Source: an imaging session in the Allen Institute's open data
# A visual cortex that changes mode when the mouse brakes

This mouse did her visual task as a series of sprints. She ran hard, braked, licked the water spout and set off again, 548 times in an hour. Her primary visual cortex (V1) switched with her. While she ran, a familiar picture excited the local population for as long as it stayed on the screen. When she stopped, the same picture caused at most a short burst and then pushed the population below its starting level.

The switch was uneven in depth. A thin band of cells about 205 µm down kept reporting the appearance and disappearance of each picture whatever the legs did. Cells only 38 µm deeper lost most of their response. That contrast is visible because nearly four thousand neurons in one column of cortex were watched at once.

## The circuit and the experiment

Signals from the eye pass through the thalamus and enter V1 mainly in its middle layers. From there they spread to the upper layers, which talk to other cortical areas, and to the deep layers, which also project below the cortex. Local inhibitory neurons limit how long each response lasts. Inputs related to movement and arousal adjust the whole arrangement.

The animal was a six-month-old female whose neurons, excitatory and inhibitory alike, made a fast calcium indicator concentrated in the cell body (ribosome-tethered jGCaMP8s, under Snap25 control). She ran on a disc with her head fixed under a two-photon microscope. The recording holds 3,925 cell bodies in eight planes, each 400 µm wide, at nominal depths of 46 to 320 µm. Each plane was imaged 9.5 times a second. Most cells are presumably excitatory, but types cannot be told apart here. Activity is given as percent change in fluorescence (ΔF/F).

She was at a late stage of training in change detection. One of eight natural pictures flashed for 250 ms every 750 ms, with grey between, and licking 150 to 750 ms after a change of picture earned water. On 189 occasions a flash was left out. She caught 169 of 218 changes (78%) and licked on 8 of 32 sham changes. She also guessed by timing: her chance of licking at a repeated picture rose from about 3% soon after her last lick to 27% seven flashes later. Her stops came a median of 6.4 s apart and lasted 1.4 s, and 95% included a lick.

While she ran, 61% of cells were reliably excited during at least one picture, typically two of the eight. The share rose from 16% in the top plane to 87% at 243 µm. A little screen light reached the detector, and it has been subtracted. It confirmed the timing of every plane and suggests that the pictures were darker than the grey. No pupil or eye measurements were available.

## Stopping turns the late response into suppression

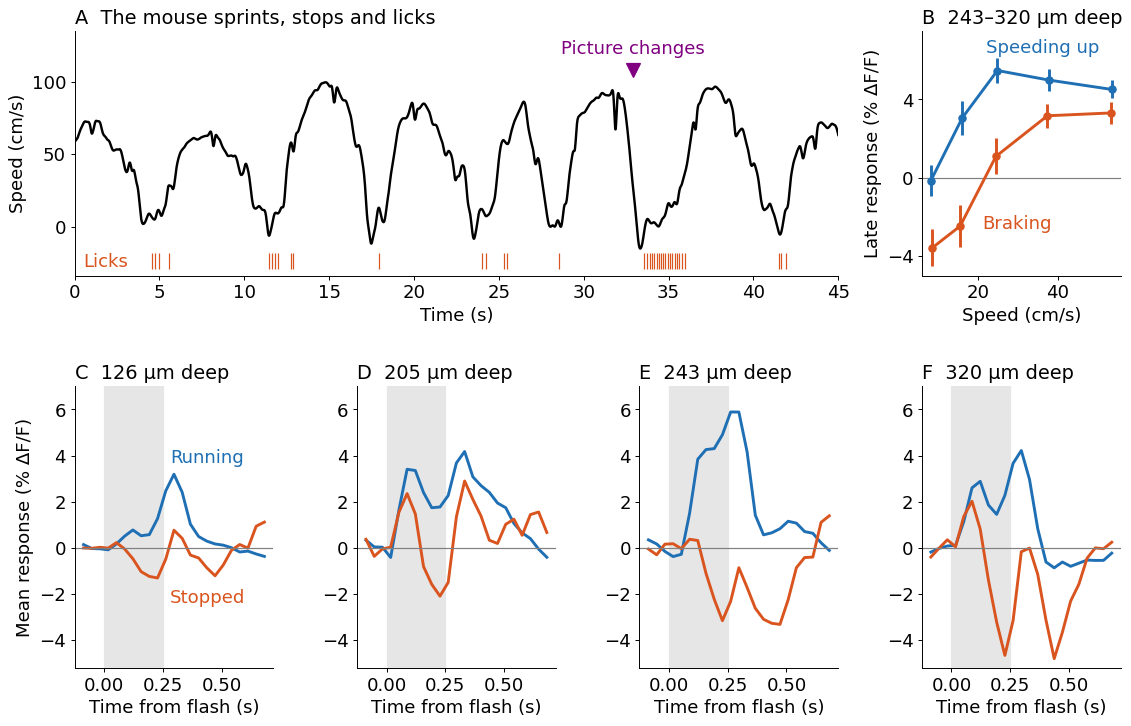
Panel A shows the sprint cycle. Panels C to F compare repeated pictures seen while running (above 20 cm/s, 2,898 flashes) with those seen while stopped or nearly so (below 8 cm/s, 646 flashes). Speed is averaged from 0.2 s before to 0.6 s after picture onset. Grey shading marks the picture.

The two conditions diverge most in the late part of the response, 170 to 275 ms after onset. In the three deepest planes, the average cell was then 3.8% above its pre-flash level during running and 3.2% below it during stops. Each figure is uncertain by about half a point. The deep population dipped on 71% of stopped flashes and 16% of running ones. It reversed sign for all eight pictures and in both halves of the hour. The upper planes reversed more weakly. A second trough followed about 200 ms after the picture vanished.

Much of the first volley survived in well-driven cells, although it nearly vanished from the averages at 126 and 243 µm. For their preferred pictures, cells at 205 and 320 µm kept 88% and 85% of their early response during stops, but only 54% and 35% of their late response. Cells at 243 µm kept 62% early and 24% late. These cells therefore still responded, and the reversal belongs to the population as a whole.

Stopping cost some information. The late response of 390 random cells identified the picture on 95% of running flashes and 73% of stopped ones, where chance is 12.5%. Their absolute activity, which includes traces of earlier flashes, lost less (99% against 90%).

Licking does not explain the reversal. Slow flashes without licks still suppressed the deep cells (−2.8%), and running flashes with licks still excited them (+4.3%). Nor does a steady fade or a shift of the brain during stops. On 25 occasions when a flash was omitted during a stop, there was no trough (+0.8%). The picture itself triggers the suppression.

Electrical recordings have shown that V1 neurons change from transient to sustained responses when mice run (Horrocks and colleagues, 2024, Nature Communications). This session shows the change taking place within stops of a second or so, in an animal busy with a task. Probably the first volley recruits inhibition that wins when the mouse is still, or the thalamus falls silent after an initial burst. The two troughs resemble the 3–5 Hz rhythm that the same study found in still mice. However, the onset and offset of the picture could each produce one trough, and imaging this slow cannot resolve such a rhythm.

## The cortex switches while the legs are still braking

Speed alone did not set the response (panel B, with 95% intervals). At about 25 cm/s, the deep cells gave a late response of 5.5% if the mouse was speeding up and 1.1% if she was braking, from similar starting levels. At about 16 cm/s the values were +3.1% and −2.5%. The cells began to change mode before she came to rest.

The switch kept pace with the legs but did not clearly precede them. Flash by flash, the late response correlated at 0.51 with her speed at that moment, counting all speeds above 30 cm/s alike. It matched her speed 0.2 s later about equally well, and her speed half a second before the picture hardly at all (0.06). Flashes picked solely because she had just been slow gave almost no net response (−0.5%), since she was often already setting off again. Across the hour, deep fluorescence followed her speed within about 0.1 s.

Stops also differed among themselves. At equally low speeds, mean activity at 243 µm was 5.6% in unrewarded stops and 0.8% just after a reward, against 10.6% during running. After missed changes it was 4.2%, although there were only 15 such cases. Drinking was the quietest state among those compared. It brought four times as much licking as other stops, so the reward itself need not be the reason.

A plausible cause of the switch is a central signal that accompanies the decision to move or settle, carried by acetylcholine, the thalamus or motor cortex. That is a guess. Eye movements and pupil changes could follow the same cycle, and a weak visual response might itself encourage braking.

## A thin band reports onsets and offsets in either state

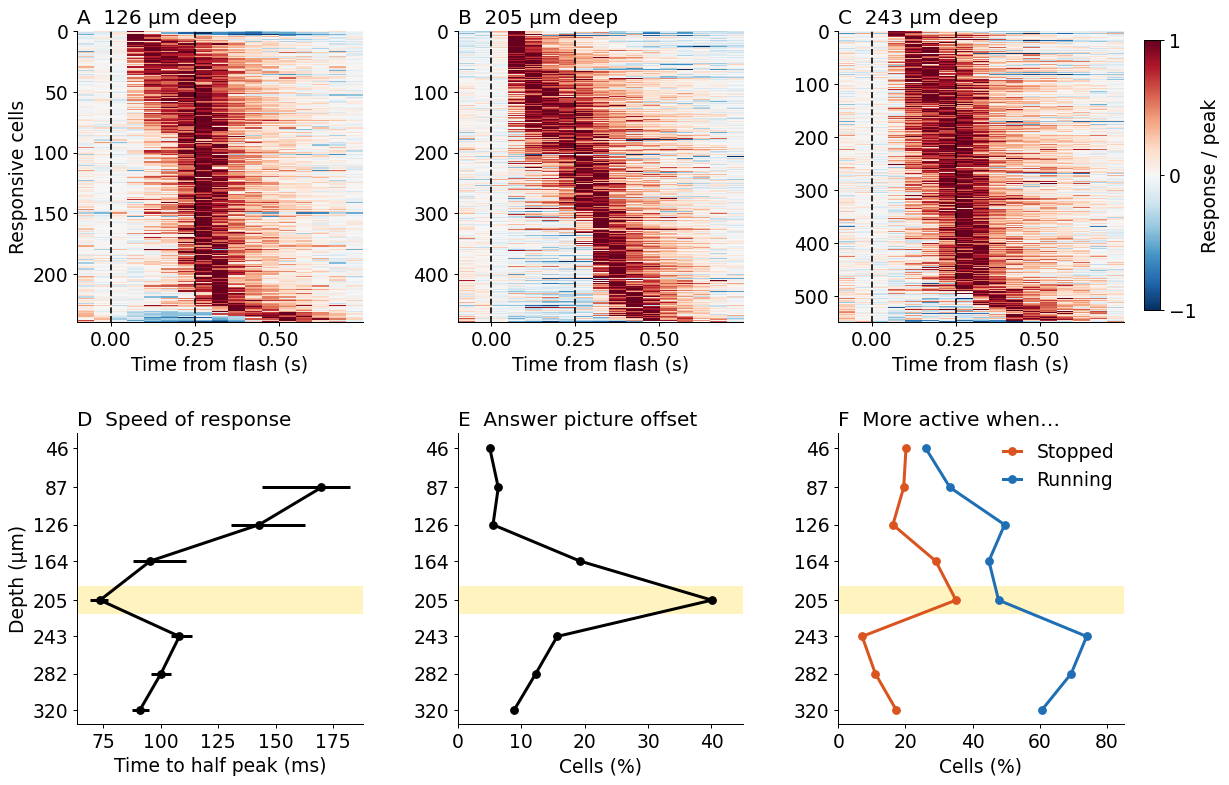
Each row in panels A to C is one cell's response to its best picture, with the picture chosen and the rows ordered on separate trials. Dashed lines mark onset and offset. At 126 and 243 µm, most cells build to a peak near the end of the picture. At 205 µm, many fire briefly at its start, and many others wait until it has gone.

Cells in this band were the fastest in the column. They reached half their peak in a median of 74 ms, against 108 ms at 243 µm, 143 ms at 126 µm and 170 ms at 87 µm (panel D). These times describe how calcium builds up, so they mix the delay to the first spike with the persistence of firing. A second, milder speeding appeared at 320 µm (91 ms).

Forty percent of cells at 205 µm responded to the disappearance of a picture that had not excited them just beforehand. The share was 19% one plane above, 16% one plane below and about 6% near the surface (panel E). These offset responses averaged 26% during running and 23% during stops, and they were absent when the flash was omitted. Some may be responses to the screen brightening as the grey returns. The band stood out in all four quarters of the field, and also when the surrounding tissue's glow was left unsubtracted.

The large fall in activity at stops began just below the band. Averaged over the flash cycle, activity went from 7.3% to 6.1% at 205 µm, but from 10.6% to 3.4% at 243 µm. An estimate of firing rose by 13% in the band and fell by 31% beneath it. The two top planes also changed little.

The band's steady average hid large opposing changes. There, 35% of cells were more active during stops and 48% during running, whereas at 243 µm the shares were 7% and 74% (panel F). The typical cell in the band shifted by about 5 points between states, against 7 points one plane deeper. Both planes felt the stop, but only the deeper cells moved mostly in one direction.

Fast onset and offset responses that survive a change of state are what one expects of cells driven directly by the thalamus. The slower cells just below may rely more on recurrent excitation that weakens at stops. Cell size did not mark the band: bodies were about 10.5 µm across from 87 to 243 µm and grew to 12.5 µm at 320 µm. My guess is that the band lies at the border of layers 3 and 4 and that the deepest plane approaches layer 5. The nominal depths are shallow for that reading, and no anatomy confirms it.

## A changed picture breaks through the suppression

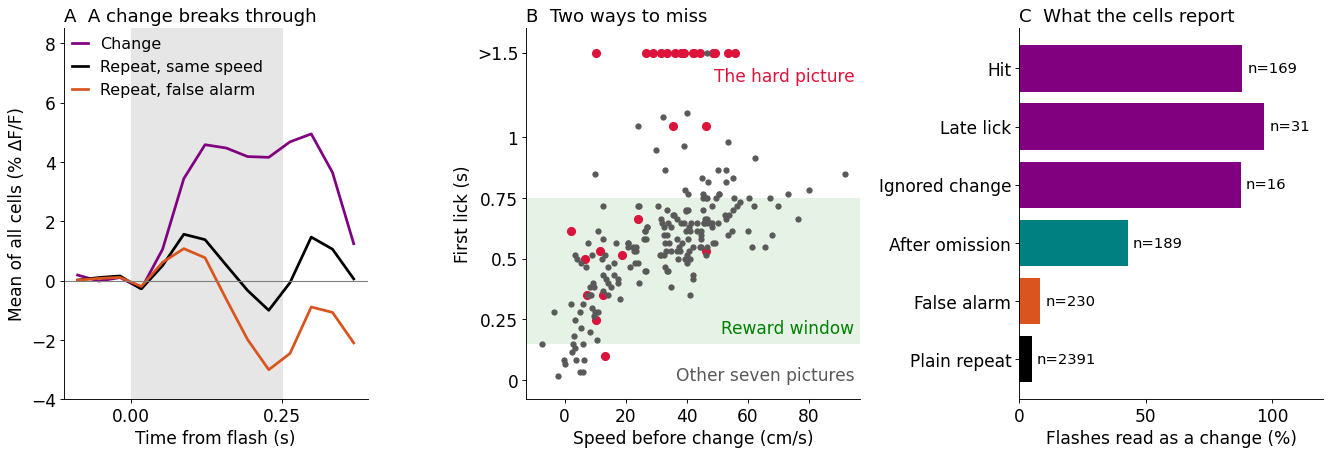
A change of picture raised the average cell by 4.1% over the flash. Repeats of the same pictures, matched for running speed and time in the session, raised it by 0.4% (panel A). Changes excited 46% of cells significantly more than these repeats did, and only 1% significantly less. The repeats are so weak partly because she usually braked hard after a change, so the matching ones fall in the suppressed state. When she was still running during the picture, changes gave 5.9% and repeats 1.9%. Even during stops, a change gave the deep cells a positive late response (+2.9%).

The preference for change was strongest in the upper planes. For a cell's preferred picture, the response to a change was 3.1 to 3.3 times the response to a repeat at 87 and 126 µm. The ratio was 1.9 in the fast band and 2.3 to 2.6 in the deeper planes. During running, the band and the plane beneath it were alike (1.7 and 1.8), while the upper planes stayed near 3.

This fits adaptation that accumulates as signals pass up from the middle layers. On that account, synapses used by the repeated picture weaken, and a different picture arrives through rested ones. Modelling of this task has shown that such adaptation can serve as the memory of the last picture (Hu and colleagues, 2021, PLoS Computational Biology).

Rest alone did restore part of the response. After an omission, the unchanged picture evoked 3.4%, against 1.8% for matched repeats, and on 43% of these flashes the population pattern passed for a change (panel C). The mouse began licking on 25% of them, compared with 11% of ordinary repeats. Yet the ones she licked at looked no more like changes in V1 than the rest, so the rebound is not shown to cause those errors.

## The cells registered the changes that the mouse missed

Her 49 misses were mostly of two kinds (panel B). In 31 she licked just too late, between 0.75 and 1.1 s after the change. She generally stopped before licking, and the faster she was running when the picture changed, the later the lick came (rank correlation 0.65). Two more misses involved premature licks. In the remaining 16 she did not lick for at least 1.5 s, and 15 of those were changes to one particular picture.

She caught 33% of changes to this hard picture and 84% of the others. When she was running faster than 25 cm/s, she caught it once in 17 tries. Its few successes may mostly have been timed guesses. Changes to it also drove the weakest early population response of the eight, 1.7% against 3.5% for the rest.

Even so, the information was in V1. A weighted sum of the cells, tested on trials not used to set the weights, flagged 88% of hits and 90% of misses as changes while flagging 5% of plain repeats (panel C). It flagged 14 of the 16 ignored changes. It flagged only about one in ten of the repeats at which she licked by mistake, so it was not simply reading her movements. Those false alarms came with the suppressed response typical of braking.

Once picture and speed were allowed for, the population response did not differ detectably between hits and misses. Most errors therefore seem to arise beyond this patch of cortex. One guess is that later circuits respond to the overall size of the early volley, so that a weak but distinctive pattern fails to interrupt a sprint. That idea rests on a single picture.

## One cell in eight ramps up through a missing flash

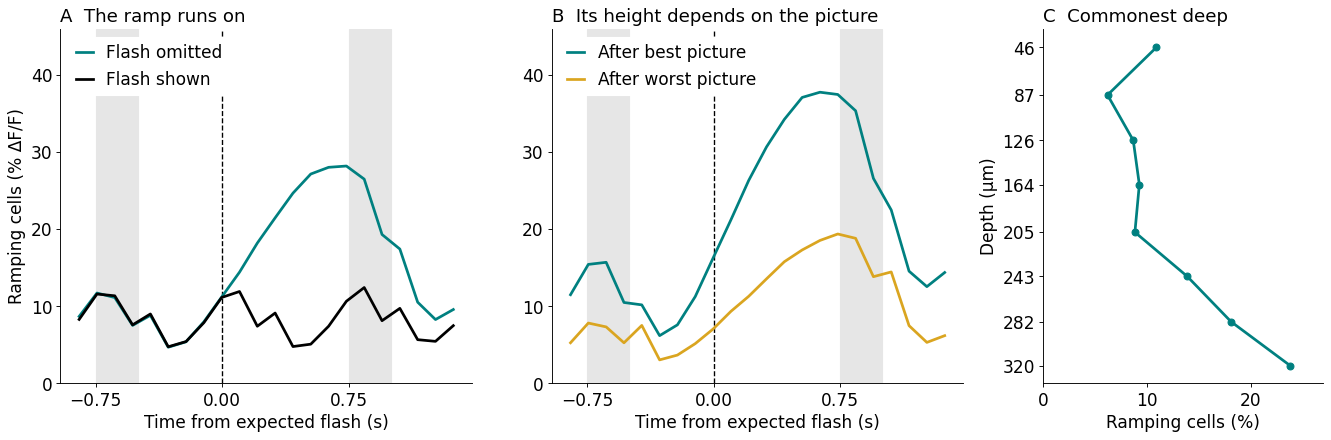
When a flash was omitted, 471 cells (12%) climbed steadily through the gap. Almost none did so at randomly chosen ordinary flashes. The climb began about 250 ms before the flash was due, as it did in every grey interval. Normally the next picture cut it short. Without that picture it carried on smoothly, from about 5% to 28% (panel A). It was as large in the last third of the hour as in the first, and it persisted without licking and during stops.

Such ramps are known in VIP inhibitory neurons of the upper layers (Garrett and colleagues, 2020, eLife). Here they were commonest deep, in 24% of cells at 320 µm against 6–9% between 87 and 205 µm (panel C). That is too many, and in the wrong place, for VIP cells alone to be a likely explanation.

Nothing special happened at the moment the flash failed to come, which agrees with electrical recordings in this task (Nitzan and Buzsáki, 2025, Science Advances). Release from picture-driven inhibition is the simplest account. The ramp did overshoot the 10–14% that these cells held on a prolonged grey screen, which suggests a rebound as well.

Unexpectedly, the ramp depended on which picture had been repeating. On held-out omissions, cells reached about 37% after their best picture and 18% after their worst (panel B). A full second after the last picture had vanished, the population still identified it 90% of the time, while shuffled labels gave at most 21%. Nitzan and Buzsáki could not read picture identity from spikes during omissions.

Lingering calcium probably explains part of that disagreement, since accuracy fell to 62% with an estimate of firing that discounts slow decay. But a fading trace would shrink the difference between best and worst pictures, and that difference grew about sixfold along the ramp. Estimated firing also climbed nearly twice as high after the best picture. Each picture may leave its own pattern of adaptation and rebound. This need not be a prediction of the picture to come.

## Single cells drift while the population stays readable

Picture preferences shifted within the hour. For the typical responsive cell, two independent measurements of its profile across the eight pictures correlated at 0.75 within the same 20 minutes. They correlated at 0.56 between the first and last 20 minutes. The best picture agreed in 61% of cells within a period and 46% across periods. Cells at 320 µm were steadiest (0.85 falling to 0.77), and those at 243 µm changed most (0.73 to 0.48).

The planes moved less than 1 µm in depth, and her running speed and hit rate were nearly the same in the two periods. Slow changes in gaze, pupil size or thirst remain possible causes, so this need not be synaptic change. The drift cost the population almost nothing. A readout built on the first 20 minutes named the picture on 99% of running flashes in the last 20, probably because each picture is spread over hundreds of cells whose shifts largely cancel.

## What this column appears to do

In this one mouse, a fast band of cells signalled the start and end of each picture in either state. The cells below it sustained their response during running and cut it short during stops, and they let a changed picture through in both. Whether the band is a general feature of V1, and which inputs throw the switch, will take other animals and identified cell types to settle.

